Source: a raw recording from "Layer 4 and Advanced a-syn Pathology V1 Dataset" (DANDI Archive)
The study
Alpha-synuclein preformed fibrils, which seed Lewy-like aggregates, were injected into mouse primary visual cortex (V1), and neuronal calcium was imaged there in vivo, in layer 4 at 3-6 months and at an advanced stage at 11-13 months after injection.

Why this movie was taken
It is one of many recordings made to follow cortical activity; nobody chose it for what it shows, and it may be uneventful. It is a spontaneous activity run in live Thy1-jRGECO1a mouse 1214, 11 months after injection; the file does not say whether this mouse got fibrils or was a control. Two-photon imaging of jRGECO1a, a red calcium indicator in excitatory neurons that brightens when they fire and does not label aggregates. Left: fluorescence, fixed contrast. Right: same field, dF/F above each pixel's 30th percentile in this clip, black 0% to white +81%; fine speckle is noise, embossed edges are tissue motion. Raw rate 10 Hz; 4 raw frames averaged per frame, 150 frames, 0 to 59.6 s, an excerpt (raw frames 1871-2470 of 3000). Rigidly aligned, smoothed in time and space, so brief events are blurred. Scale not recorded; the picture may be rotated or mirrored.

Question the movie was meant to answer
Which cells, if any, change in calcium signal without a set visual stimulus, when, where, and are any changes shared between cells?

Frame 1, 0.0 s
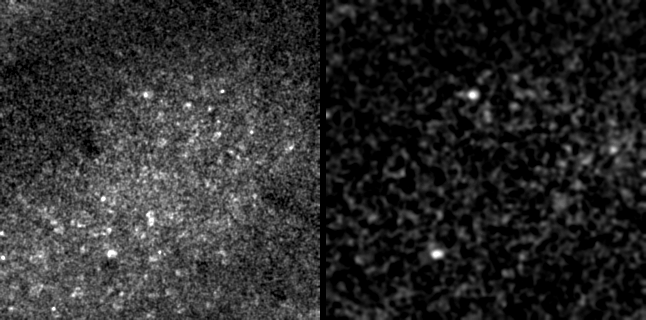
The system is a patch of primary visual cortex in a living mouse, where excitatory neurons carry jRGECO1a. When such a neuron fires, voltage-gated channels admit calcium, the indicator brightens within tens of milliseconds, and the signal fades over roughly a second or less as pumps and buffers clear the calcium. Without a set stimulus, firing is driven by recurrent cortical input, ongoing thalamic input and the animal's arousal. The recording asks which neurons become active, and whether they do so together, 11 months after injection. In other work, seeded alpha-synuclein accumulates in neurons and disturbs synapses, but this animal's treatment is unknown and aggregates are not labelled.

At the start the network is mostly quiet, with sparse activity. Two well-separated compact structures, probably somata or thick dendrites cut in cross-section, stand clearly above their own baselines, and each matches a bright spot in the raw fluorescence. Their simultaneous elevation could be shared input or chance; one frame cannot decide. Many other bright spots show little rise, so their brightness probably reflects indicator content or resting calcium rather than firing. A faint, patchy elevation around one smaller spot toward the tissue's edge may be weak neuropil activity, though it barely exceeds noise.

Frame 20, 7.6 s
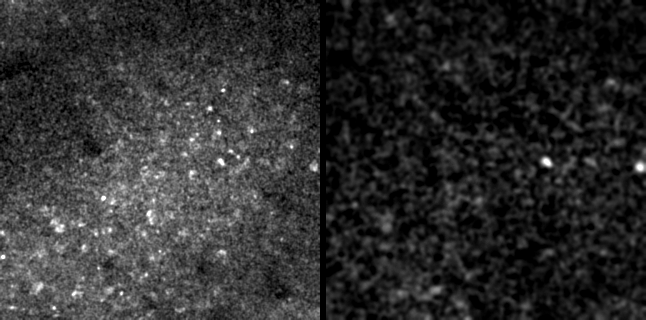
The network fires sparsely, with the active neurons changing from moment to moment. Both initially active structures return close to baseline by 1.2 s, as calcium is cleared, while about five others, scattered across the field, are elevated together. Several of these remain dimly elevated at 2.4 s and most are nearly gone by 4.0 s. In other Thy1-jRGECO1a mice the indicator loses half its signal in 0.11 to 0.18 s (PMC6181368), so transients lasting 1 to 3 s probably contain repeated spikes. One structure then rises at 5.2 s and another more weakly around 6.0 to 6.4 s, before two new, well-separated ones light up at 7.6 s. Both also brighten in raw fluorescence, supporting calcium entry over noise.

The cluster near 1.2 s may reflect a brief shared drive, from arousal or recurrent input, reaching a small subset of cells. A modest, uneven diffuse rise accompanies it, with tissue fluorescence about 8% above its 2.4 s level, so neuropil input probably rises too. A similar diffuse rise near 5 to 6.4 s comes with only a few active structures, so the two do not match one to one. Most bright structures stay near baseline. Chance overlap remains possible until the same group is seen to fire together again.

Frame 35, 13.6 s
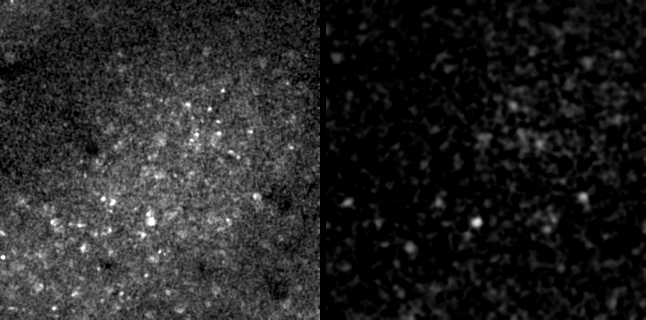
The network passes from one small active set, through a pause in compact firing, to a different set. Of the two structures firing at 7.6 s, one is back near baseline by 8.8 s and the other only faintly elevated, consistent with calcium clearance. Two of its neighbours are then elevated, one of them already faintly up at 7.6 s, which may reflect shared local input or processes of one cell. By 9.6 to 10.4 s almost no compact signal exceeds noise, although a faint diffuse rise returns at 10.4 s.

Activity returns at 11.6 s with one clear structure and a few weaker ones. By 12.0 s an upper structure becomes the strongest, together with one member of the 1.2 s group, and diffuse signal is highest at 12.0 to 12.4 s, so shared input to the neuropil probably rises as these cells fire. A central structure and another near the tissue's edge follow at 12.8 s. The central one stays bright at 13.6 s, in raw fluorescence too, suggesting a burst or renewed firing. By then the edge structure has faded, another has risen, and the 11.6 s structure is weakly up again.

This staggered recruitment after a lull could reflect a slow change in arousal. Only one member of the 1.2 s group clearly returns, so that group does not recur as a whole. Diffuse signal has fallen again by 13.6 s.

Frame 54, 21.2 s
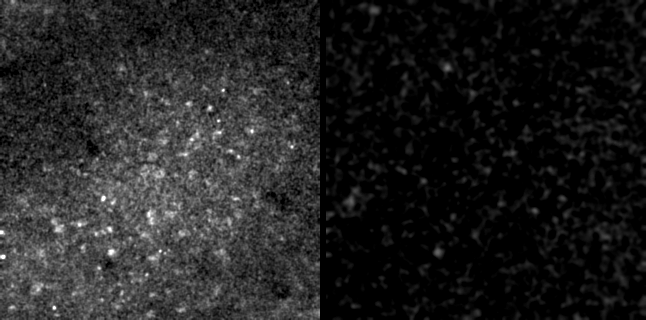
The network falls nearly silent, then briefly recruits several neurons together before quieting again. The central structure is back near baseline by 14.8 s, so its calcium clears within 1.2 s without obvious renewed firing. Single, different structures rise at 14.8 and 16.0 s, a third is clearest at 16.8 s, and almost nothing exceeds noise at 17.6 s.

By 18.4 to 18.8 s two structures rise strongly and about three more weakly, widely separated. The strongest also brighten in raw fluorescence, supporting real calcium entry. A faint, diffuse elevation accompanies them, as at 1.2 s. This is probably neuropil calcium from shared input, perhaps an arousal fluctuation. The group is near baseline by 20.0 s, suggesting a brief drive rather than sustained firing.

Only one other structure, already weakly up at 18.0 to 18.4 s, is clear at 20.0 s, and another is weakly up at 21.2 s. Many steady bright points never flicker. In other work jRGECO1a accumulates in lysosomes (PMC4846379; PMC6181368), so some may be indicator deposits rather than active cells.

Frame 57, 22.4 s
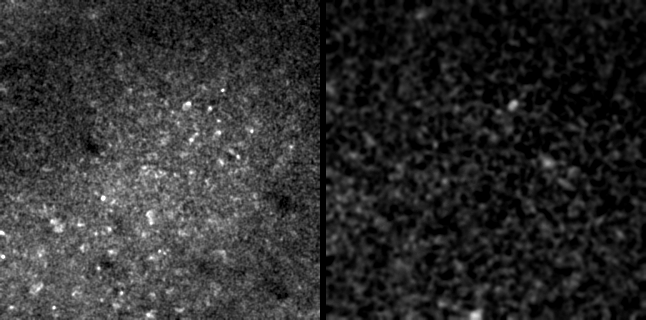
The network leaves its quiet phase as three widely separated structures, probably neurons or their processes, become active almost together. Two of them, one in the upper part of the tissue and one at its opposite edge, begin to rise faintly at 21.6 s, are clear by 22.0 s and stay up at 22.4 s. A third, between the field's centre and its side, follows most clearly at 22.4 s. The upper one is the structure that was still up at 20.0 s, so that neuron is firing again. All three also brighten in raw fluorescence, which favours calcium entry. The sustained signal suggests several spikes, although the temporal smoothing lengthens it.

A diffuse elevation grows over the same second across much of the tissue, as at 18.8 s, raising tissue fluorescence by about 9%. This is probably neuropil calcium from a shared input or a rise in arousal. Steady bright points do not dim as it grows, so loss of focus is a poor explanation. The weakly active structure at 21.2 s meanwhile returns to near baseline, as its calcium clears.

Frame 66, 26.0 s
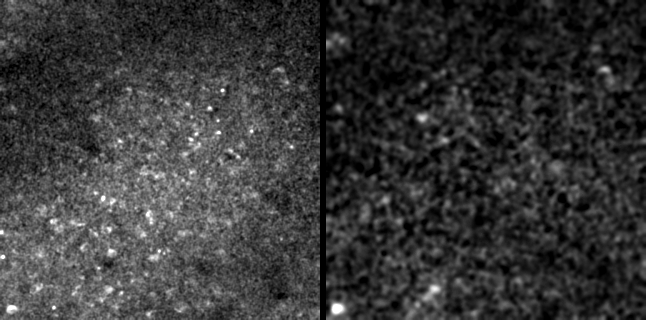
The network passes activity through two loose waves of different neurons, separated by a quieter moment. The upper and bottom-edge structures active at 22.4 s stay elevated at 23.2 s, then decline at different times: the upper one by 23.6 s, the bottom one around 24.0 s. This suggests renewed firing of different length in each. One structure peaks at 23.2 to 23.6 s and fades, while another builds to a peak at 24.0 s alongside a ring-shaped cell. The ring fits a soma whose nucleus excludes indicator, so at least some active structures are cell bodies.

At 24.8 s only a few weak signals remain. A second set then builds from 25.6 s, and by 26.0 s a corner structure has the strongest rise, supported in raw fluorescence, probably a burst. A curved profile, perhaps a soma rim, brightens on the opposite side.

Diffuse elevation peaks at 24.0 s and returns, stronger, at 26.0 s, consistent with shared input reaching the neuropil across the tissue. The active groups do not clearly repeat.

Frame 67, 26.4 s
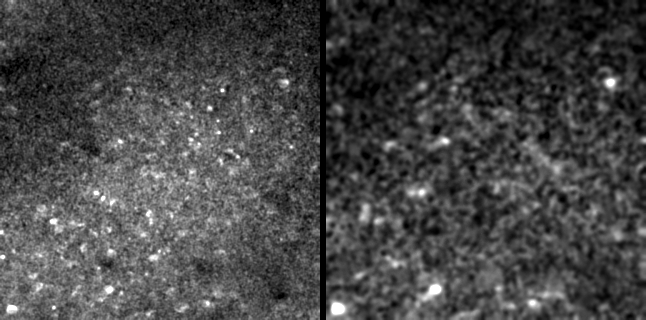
The network recruits more neurons within 0.4 s, extending the wave that began at 25.6 s into the broadest co-activation so far. The corner structure stays strongly elevated, and a bottom-edge neighbour, already rising at 26.0 s, becomes nearly as bright, suggesting continued firing in one and a growing burst in the other. A close pair, an elongated structure and several weaker spots join across the field, while one structure active at 26.0 s fades. The clearest recruits brighten in raw fluorescence too, which favours calcium entry, probably through a shared recurrent or arousal-related drive.

Beside the curved profile, a compact spot now rises sharply as the curve dims. This could be another part of the same cell or an adjoining process starting to fire.

The neuropil joins in strongly: tissue fluorescence is about 16% above its 25.6 s level across the whole patch. Steady bright points keep their brightness, so neither loss of focus nor a general brightness change explains the rise. Axons and dendrites carrying the shared input are the likely source, since neuropil signals in V1 are known to be coherent over such patches (PMC5519560).

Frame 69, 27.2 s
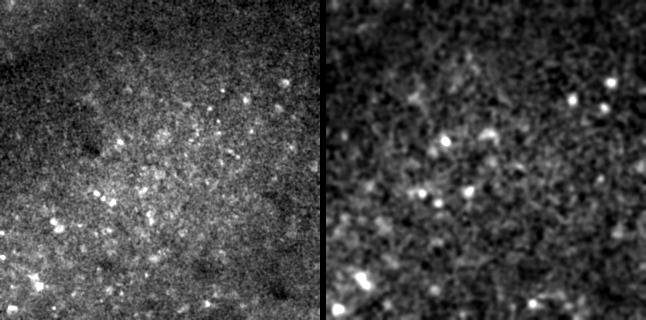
The network reaches the height of its wave while individual neurons peak at different moments, so the shared drive is probably staggered rather than a single synchronous volley. The corner structure stays strongly elevated. Its bottom-edge neighbour stays at its peak through 26.8 s and only weakens by 27.2 s, as its firing slows and calcium clears. Over the same interval an adjoining pair near the corner rises, and two structures join the compact spot beside the earlier curved profile, which peaks at 26.8 s. Near the centre, the elongated signal sharpens into a strong compact one, while two new structures brighten beside the close pair, whose weaker member fades.

The clearest recruits also brighten in raw fluorescence, favouring calcium entry. Nearby recruits could be separate neurons sharing local input or processes of one cell. The diffuse signal peaks at 26.8 s, with tissue fluorescence about 18% above its 25.6 s level, and is slightly lower by 27.2 s while compact activity is still near its maximum. The neuropil and many cells thus rise together, which fits a shared input, but the local signals stand well above the neuropil and outlast its peak.

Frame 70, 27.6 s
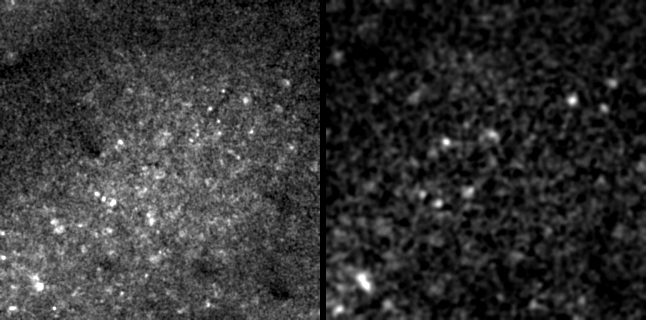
The wave is now subsiding: the shared drive has probably weakened, and most active neurons are clearing calcium faster than new spikes admit it. No clear new structure joins. The corner structure, strongly elevated since 26.0 s, is declining, and the bottom-edge neighbour nears baseline. The central compact structure dims without vanishing, as expected for a transient caught mid-decay.

The decline is uneven. The adjoining pair near the corner stays strongly up, in raw fluorescence too. The compact spot beside the earlier curved profile, the strongest of its trio at 27.2 s, falls furthest, while the two structures that joined it later persist, one of them still strong. Within the close pair, one member fades more than the other. These differences suggest continued firing in some neurons, and that neighbours are not simply one signal. Late recruits tend to outlast early ones, as expected if each fires only briefly after its own onset.

Diffuse elevation drops across the tissue at the same time, consistent with neuropil input ending together with somatic firing. A small focus change could lower both, but it would not readily spare the persistent structures.

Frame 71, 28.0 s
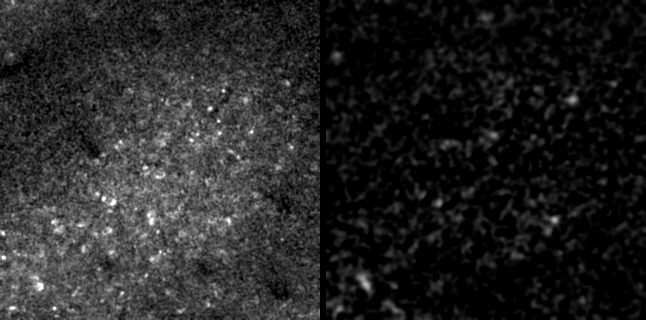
The wave collapses into near-quiet as the remaining active neurons mostly stop firing and clear calcium, with no sign of the shared drive continuing. The adjoining pair near the corner is still among the clearest signals but has fallen well below its 27.6 s level, which suggests decay rather than continued firing. One member of the close pair remains weakly up while the other nears baseline. Of the trio on the opposite side, the compact spot beside the earlier curved profile is almost gone, and only the most persistent of its companions is still visibly up. Away from this group, one structure begins to rise in raw fluorescence too, so a few neurons may still be recruited independently.

A strong compact signal beside a dark vessel-like gap shrinks to a faint arc within 0.4 s. That fits calcium clearance once firing stops, because jRGECO1a loses half its signal in 0.11 to 0.18 s in other Thy1 mice (PMC6181368). Diffuse signal drops as fast, bringing tissue fluorescence about 20% below its 27.2 s level. Cells and neuropil therefore lose their drive almost together, and no large change in focus is needed to explain it.

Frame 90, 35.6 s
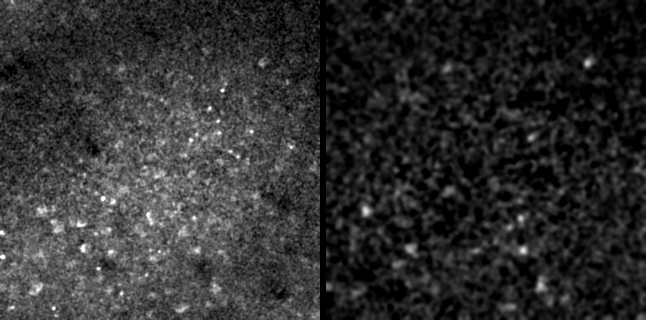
The network drops to its quietest background so far, with neurons firing one at a time, then recruits a scattered group. The structure that began to rise at 28.0 s peaks at 28.4 to 28.8 s while the tissue around it is darkest, and declines by 29.6 s. A burst can thus occur without any diffuse input signal. A local cluster in the upper tissue is weakly up near 28.8 s, which favours local input to neighbouring neurons, and another structure stays modestly up to 29.6 s. One member of a bright central pair climbs at 29.6 s, peaks at 30.0 s in raw fluorescence too and clears by 31.2 s, probably a burst in one cell. A different structure follows at 31.2 s.

Diffuse elevation at 32.0 s brings only a few weak compact signals, and little exceeds noise at 33.2 s, so neuropil-like signal and cell activity are not tightly coupled. A few structures rise weakly at 34.0 to 34.4 s. By 35.6 s about five, widely separated, are elevated together, several in raw fluorescence too, with diffuse signal across the tissue. Shared input probably drives them, although chance overlap is possible in so small a group.

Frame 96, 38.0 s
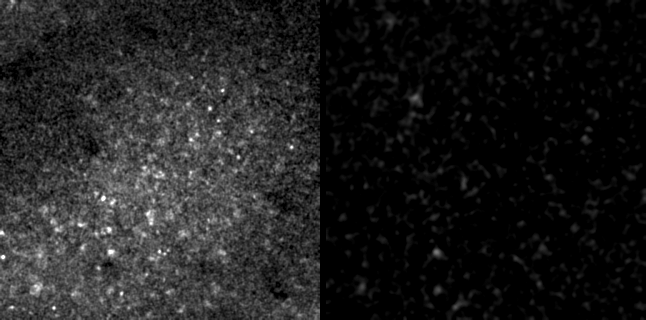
The network widens the scattered group briefly, passes activity to two later neurons, then falls almost silent. Most of the 35.6 s group is still elevated at 36.0 s, and its strongest rise then is near the tissue's side, also visible in raw fluorescence. Co-activation is broadest at 36.0 to 36.4 s, while diffuse signal is at its plateau, and by 36.8 s these signals are mostly near baseline, so the shared input was probably brief.

A structure above the dark vessel-like gap is up at 36.0 s, is strong at 36.4 to 36.8 s, and declines over about a second, consistent with a burst followed by a few late spikes and calcium clearance. A well-separated lower structure rises abruptly at 37.2 s, as the first one wanes, and is faint by 38.0 s. This offset suggests separate firing rather than one synchronous volley.

Diffuse elevation persists through 37.2 s and drops almost everywhere by 38.0 s, after most of the group had faded. Neuropil input has probably ended. Steady bright points keep their contrast through this fall, so a field-wide focus or brightness change is a poor explanation.

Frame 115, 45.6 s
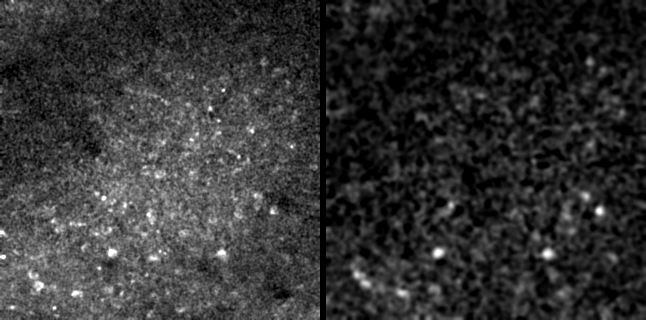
The network stays sparse for several seconds, then abruptly recruits a widely spread group. Little exceeds noise at 39.2 s, and a few scattered structures rise by 41.2 to 42.0 s. An upper one, first up at 40.8 s, is strong again at 43.2 to 43.6 s and remains weakly up for about two more seconds, so that neuron probably fires repeatedly while the other structures return toward baseline. At 44.4 s a modest diffuse elevation comes with almost no compact activity, again showing that the two need not rise together.

By 45.6 s two well-separated lower structures and one beside the dark gap at the tissue's side rise strongly, with a weaker neighbour and an arc of spots near the corner. Most brighten in raw fluorescence, favouring calcium entry. Shared recurrent or arousal-related drive is plausible, but their onset order within 1.2 s is unresolved. One of the lower pair matches the structure still fading at 38.0 s, and the arc includes the pair that was strong at 27.6 s, so individual neurons can rejoin different groups. Diffuse signal strengthens too, consistent with neuropil input. A thin process newly visible in raw fluorescence may be an active dendrite or a structure brought slightly into focus.

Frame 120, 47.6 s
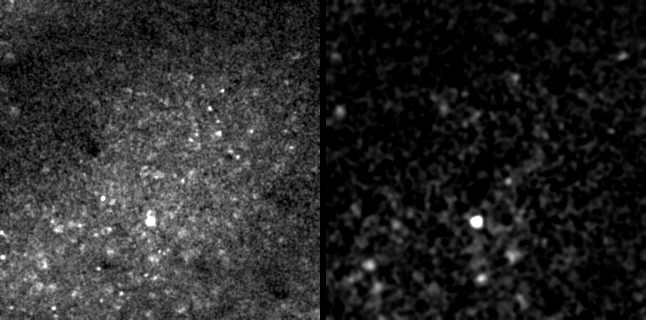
The group recruited at 45.6 s stops firing and activity passes to other neurons one after another, so the network again behaves as a staggered relay rather than one volley. The lower pair and the structure beside the dark gap dim by 46.0 s and are nearly at baseline by 46.4 s, as calcium clears. Meanwhile one structure toward the tissue's side appears at 46.0 s, is strongest at 46.4 to 46.8 s and is faint by 47.6 s, consistent with a short burst. The bottom-edge neighbour from the 26 s wave peaks with it but fades sooner, and the corner arc breaks into separate spots that decline unevenly.

A central structure, the same one that was bright at 13.6 s, then switches on between 46.4 and 46.8 s and is the strongest signal at 47.2 to 47.6 s, clearly in raw fluorescence too. Its close neighbour does not brighten comparably, which favours a burst in one neuron or process, with only weak company below it. Diffuse elevation falls as this signal peaks, so the firing does not need strong field-wide input.

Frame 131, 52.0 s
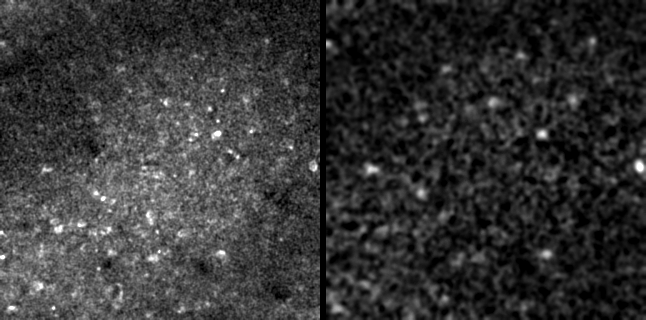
The network hands activity from one neuron to the next for about four seconds, then recruits a scattered group. The central structure stays near its peak to 48.4 s, then declines and is faint by about 50.0 s. That fall of over a second is far slower than the 0.11 to 0.18 s half-decay measured in other Thy1-jRGECO1a mice (PMC6181368), so the neuron probably keeps firing at a falling rate. As it declines, an upper structure rises from weak at 48.4 s to strong at 49.2 to 49.6 s. Another toward the side, barely up at 49.6 s, is very bright by 50.0 s, in raw fluorescence too, probably from a burst; it is largely gone by 52.0 s. Each peaks with little company, which favours separate firing over a shared volley.

By 51.6 to 52.0 s the upper structure is active again, with a ring-like probable soma at the tissue's edge and several others; two were already weakly up at 51.2 s. Shared input is plausible, and diffuse signal returns. Another ring appears in raw fluorescence with little dF/F rise, so a slight focus shift may contribute.

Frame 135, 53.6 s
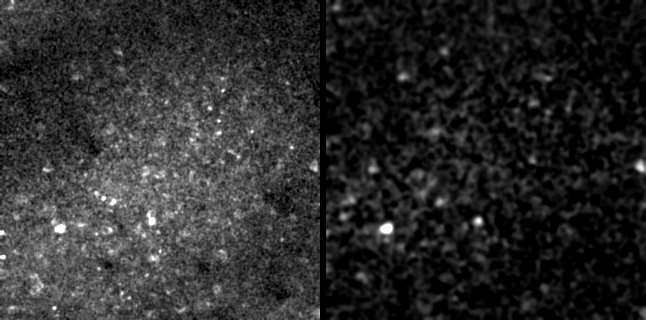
The network hands activity from the scattered 52.0 s group to two strongly active neurons or processes that have both fired before, and the original group does not end together. The upper structure is already faint at 52.4 s, while one toward the side strengthens, stays up through 53.2 s and then fades, probably because it fires for longer. The probable soma at the edge dips at 52.8 s but is clearly up again at 53.6 s, consistent with renewed firing, although tissue motion matters more there.

The two strong structures are the central one that burst at 47 to 49 s and the side one that burst at 50 to 51 s. The central one begins at 52.4 s and the other appears abruptly at 52.8 s. Both are strong through 53.2 s and brighten in raw fluorescence, favouring bursts. Fired one after the other before, they now overlap, so their timing relative to each other is not fixed. The central one is declining by 53.6 s, while the other stays near its peak. Shared input could have recruited both, since diffuse signal is at a broad maximum from 52.0 to 52.8 s, but their offsets suggest each cell sets its own burst length. Diffuse signal falls by 53.6 s as this firing persists, so bursts can outlast the shared rise.

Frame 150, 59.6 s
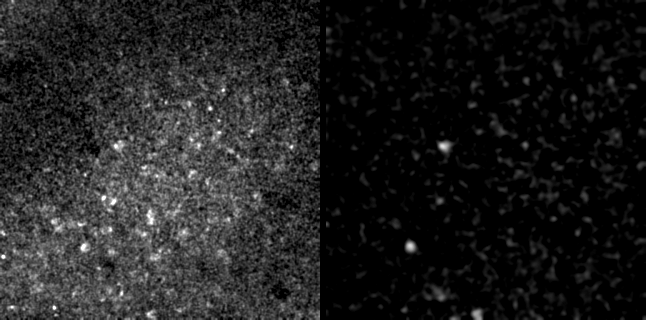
The network returns to sparse firing passed between neurons, with a near-silent moment around 55.2 s and no broad wave before the clip ends. At 54.4 s the side structure that held its peak at 53.6 s is fading and its central partner is nearly gone, while two other structures are the strongest. One of these belongs to the close pair of the 26 s wave, so another earlier participant has fired again.

A different, well-separated pair then starts together at 55.6 s. The more central one is strong from 56.0 to 57.6 s and near baseline by 58.4 s, whereas the lower one rises, dips at 56.8 s and is strongest at 57.6 s. The two overlap without sharing a time course, and such long signals imply repeated firing. An upper structure rises alone at 58.4 s.

At 59.2 to 59.6 s two separate structures are up together, one beside the dark gap. The other is the structure that opened the 11.6 s activity. Both brighten in raw fluorescence while diffuse signal drops, which favours calcium entry over a general brightness change. They could share input, but chance overlap is equally possible. A bottom-edge structure also returns, probably through renewed firing, though tissue motion matters there.

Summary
Excitatory neurons in this V1 patch fire sparsely. Spikes admit calcium, jRGECO1a brightens, and the signal fades as calcium is cleared. Signals here usually last 1 to 3 s, much longer than the 0.11 to 0.18 s half-decay in other Thy1-jRGECO1a mice (PMC6181368), so many probably reflect repeated spikes, though smoothing lengthens them. Without a set stimulus, recurrent input, thalamic input and arousal probably drive the firing.

Two separated structures were active at 0.0 s and about five at 1.2 s. Small, changing sets followed, including one near 12 s, with quiet moments around 10 s, 17.6 s and 33 s. A brief group appeared at 18.8 s. From 21.6 s activity passed loosely between neurons, and the one broad wave began at 25.6 s. It peaked at 26.8 to 27.2 s, when about 20 structures and the neuropil of the whole patch were elevated, and had largely collapsed by 28.0 s. Smaller groups formed near 36, 46 and 52 to 53 s, separated by staggered single bursts. Firing stayed sparse to the end, with two strong separate structures at 59.2 to 59.6 s.

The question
The movie largely answers this. Compact structures, some probably somata, change calcium without a set stimulus, because many brighten in both raw fluorescence and dF/F (0.0, 27.2, 45.6 and 59.6 s). They are scattered across the tissue. Changes are shared most clearly in the 26 s wave, when more structures were active together than expected if each kept its own rhythm independently. The smaller overlaps at 18.8, 36, 46 and 52 s do not clearly exceed that expectation, and the 1.2 s group is borderline. Onsets and offsets are usually staggered, and no whole group clearly repeats. The source of the shared drive is unresolved, since arousal was not shown. The movie cannot say whether alpha-synuclein matters.

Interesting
First, some sites rejoin different groups. The central structure bursts near 13, 48 and 53 s, a lower one at 0.0, 37 and 45.6 s, a bottom-edge one at 22.4 and 59.6 s, and the corner pair at 27.6 and 45.6 s. These neurons may belong to flexible ensembles. I am fairly sure of the matching positions, less sure of cell identity. Tracking somata through the full recording, against time-shuffled activity, would test it.

Second, several small bright points persist with little dF/F change. They could be lysosomal indicator (PMC4846379), autofluorescent lipofuscin or silent processes; I am sure they persist, not what they are. Spectral imaging and post-mortem LAMP1 staining could separate these.

Third, diffuse signal rises together across distant parts of the tissue and tends to rise when more structures are active (correlation about 0.6 to 0.7), yet the match is loose: one neuron fires at 28.4 s while the background is darkest, and diffuse signal rises almost alone at 44.4 s. Steady points do not brighten or blur in step with it, which argues against focus or brightness changes. Neuropil in V1 is known to be far more coherent than its cells (PMC5519560), so it probably carries shared input that local neurons follow only partly. A static second fluorophore and pupil tracking would test this.

